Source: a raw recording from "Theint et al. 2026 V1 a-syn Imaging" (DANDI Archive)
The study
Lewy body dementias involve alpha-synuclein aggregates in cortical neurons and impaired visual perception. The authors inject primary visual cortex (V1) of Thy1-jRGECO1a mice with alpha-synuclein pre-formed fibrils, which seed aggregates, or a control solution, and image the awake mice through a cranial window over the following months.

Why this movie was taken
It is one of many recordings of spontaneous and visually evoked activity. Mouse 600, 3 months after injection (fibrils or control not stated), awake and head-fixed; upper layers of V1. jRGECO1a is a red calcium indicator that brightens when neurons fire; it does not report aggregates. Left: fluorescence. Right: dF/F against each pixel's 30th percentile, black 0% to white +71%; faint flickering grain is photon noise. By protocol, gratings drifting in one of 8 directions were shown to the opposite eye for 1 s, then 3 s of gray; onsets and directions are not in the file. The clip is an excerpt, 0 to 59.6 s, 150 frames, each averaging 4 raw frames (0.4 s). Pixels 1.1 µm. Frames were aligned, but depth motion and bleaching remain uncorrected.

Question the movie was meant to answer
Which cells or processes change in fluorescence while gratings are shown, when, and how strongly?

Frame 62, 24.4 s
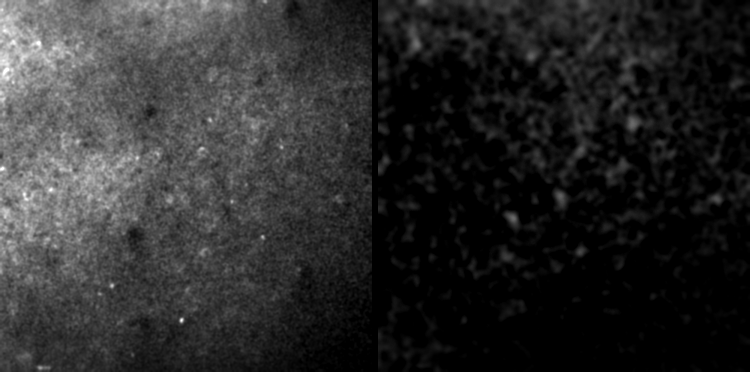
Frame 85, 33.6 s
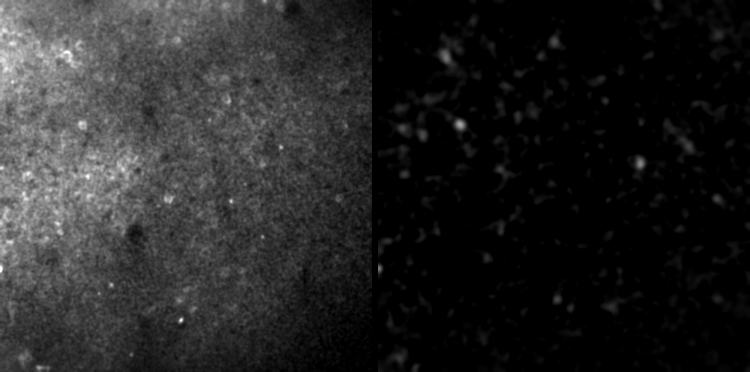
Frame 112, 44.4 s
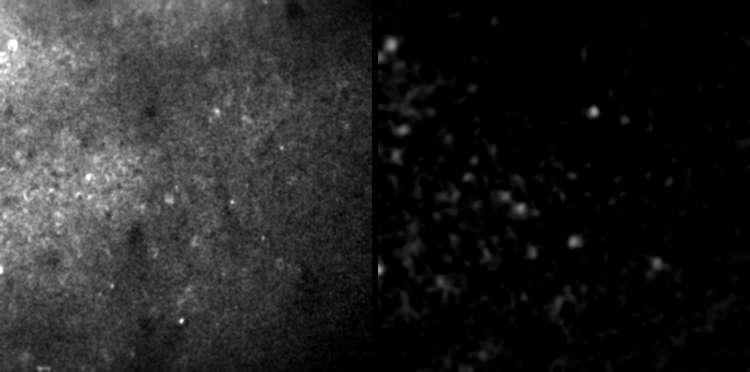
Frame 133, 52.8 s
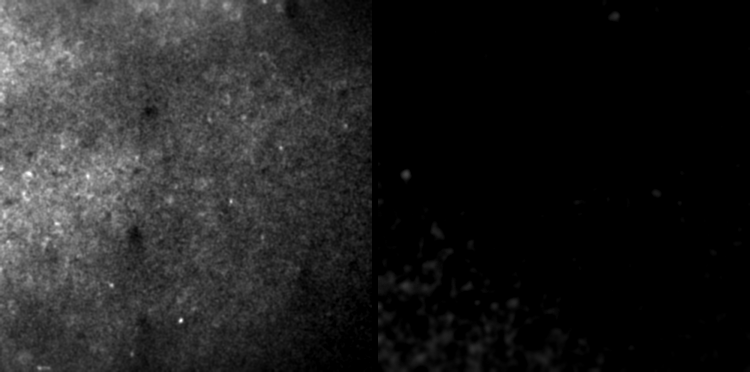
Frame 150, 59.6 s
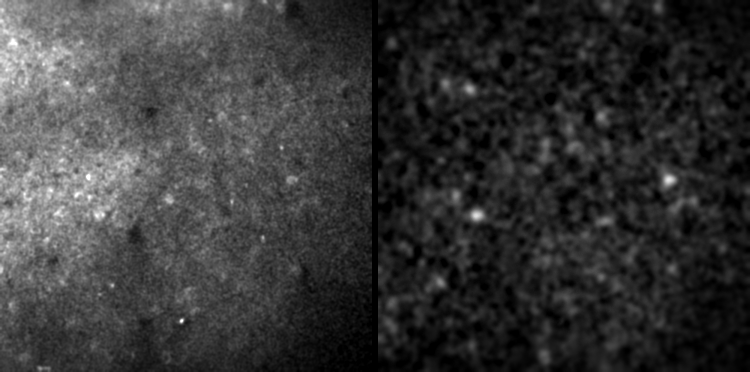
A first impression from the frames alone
One neuron fires mainly in the gray intervals and is dim just after the beats: a candidate stimulus-suppressed or pre-stimulus cell. Seen: this soma is bright at 29.2-30.4, 32.4, 33.6-34.0, 38.8, 42.4, 45.6, 50.4-50.8 and 57.6 s, mostly before the neuropil peaks (31.2, 35.2, 39.2, 43.2, 47.2, 51.2, 59.2 s). It is absent or weak in the sheet frames just after a beat (32.0, 35.6, 44.0, 47.6, 59.6 s). At 57.6 s it is back at baseline before the 59.2 s response. Known: some V1 neurons are suppressed by visual stimuli or follow behavioural state. Inference: a grating-suppressed or rebound cell, or a spontaneous burster seen by chance between beats. The notes treat these events as separate independent bursts.

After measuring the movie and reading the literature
One cell fires mostly between gratings
In a mouse watching drifting stripes, one visual-cortex neuron fired mostly in the gray pauses during the second half of a one-minute clip, but this is one of 46 cells tested, the pattern does not survive allowing for that choice, and it is not shown that the stripes silenced it.

What cannot be shown comes first. The tests the reader asked for, phase over the full recording and the same cell with a black screen, could not be run: only 60 s is available and the field was not matched in the other movies of this mouse. A direct test of whether a burst stops when the grating begins came out not significant: 3 of 3 bursts stopped, against 10 of 20 continuing elsewhere (p 0.23). Grating times are inferred from neuropil; directions are unknown.

The observation itself is right, for one cell of 46. A single ring-shaped soma is bright at the listed times and at baseline in the listed frames after each beat. With usual neuropil subtraction it had one event in the first 28 s, at 6 s, then burst until 58 s. None of its rises fell on the neuropil peak or the next two frames; random reshuffling of its bursts does this for any such window in 0.2-0.4% of cases. Locking is strong at 4 s only and has the same phase in both halves of the active epoch.

Several measurements weaken this. Without subtraction, 11% of events fall in that window over the whole clip (scan p 0.043), and in the window set by the start of the neuropil rise 20-23% remain, which is not significant. The burst at 38.8 s overlaps a beat. In the quiet epoch the soma signal rises slightly at beats (+0.066). The cell's field-wide p, 0.006 or 0.023, does not survive correction for 46 cells.

The data processing did not create the bursts. Rigid alignment, motion and focus do not follow them. Averaging four frames blurs timing to 0.4 s, too coarse to order the end of a burst and a grating's start, and cannot itself add a 4 s rhythm. The excerpt leaves eight informative cycles, and subtraction sharpens the apparent silence.

So the cell may be a slow spontaneous burster interrupted by gratings, or one that avoided them by chance; I rate these equally. Onsets scattered through the gray argue against an OFF or anticipatory cell. Other movies add little: gray-locked cells exceed chance clearly only in rec_16235869 (9 of 96), where the beat has two peaks and does not scale with brightness, and perhaps in rec_16236089 (4 of 103; 2 of 83 with weaker subtraction). With a black screen there were 0 of 145 (1 of 134).

Suppression by gratings in mouse V1 is known (PMC7591255), as is delayed reactivation (PMC4537103). The source paper could not be opened, and treatment is unknown, so nothing bears on alpha-synuclein.

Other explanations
(b) Chance plus selection, about 0.4. For: finding at least 1 mid-gray cell among 46 is expected with probability 0.24-0.37; 1/46 falls to 0/38 at factor 0.4. Against: window scan p 0.002-0.004 at 0.7 and the single sharp period. (c) Rebound or late stimulus-evoked reactivation, perhaps direction-selective, about 0.13. For: grating flashes evoke a V1 response lasting about 2 s (PMC4537103). Against: scattered latencies, and no event after the five beats from 11.2 to 27.2 s at factor 0.7; directions unknown. (d) True suppressed-by-contrast or anticipatory cell, about 0.05. Against: weak beat-locked rise in the quiet epoch, bursts ending well before the beat. (e) Processing artefact, about 0.02: the avoidance after 28 s remains at factor 0 (scan p 0.006), though subtraction makes it look cleaner; motion, focus and overlap are excluded.

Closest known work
Nearest opened: PMC7591255 (eLife 2020; passages read). Same: awake mouse V1, two-photon, eight-direction gratings, cells suppressed by high-contrast gratings (a small fraction, 1-5%, classically; many VIP cells, rare in pyramidal lines). Differs: known stimuli, many trials, identified cell classes, a statistical test against blanks. PMC4537103 (PLoS Biol 2015; passages read). Same: V1 firing in gray after gratings. Differs: brief flashes, fixed late latency. PMC6119723 (suppressed-by-contrast retinal cells; abstract only). PMC8643497 (cortical alpha-synuclein circuit dysfunction; abstract only). What is left as new: only one untested example, in a Thy1-labelled cell; no new principle.

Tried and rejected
Two overlapping cells; motion and focus drift; fixed-latency OFF or anticipatory firing; screen light leaking into the detector as the beat in this movie: beat amplitude scales with brightness (slope 0.105, 15 in the darkest tenth, 52 in the brightest), so it is mostly indicator signal, whereas in rec_16235869 it does not scale (slope -0.006), so that movie's phase reference may not be neural. My first cross-movie count was dropped because local subtraction pushes cells away from the beat; a check replaces it and recovers beat-locked cells (9 of 46 in main). My first cut-off count (0 of 9 against 43% of 28) pooled consecutive frames of the same burst; the cycle-level version is not significant. Field matching failed.

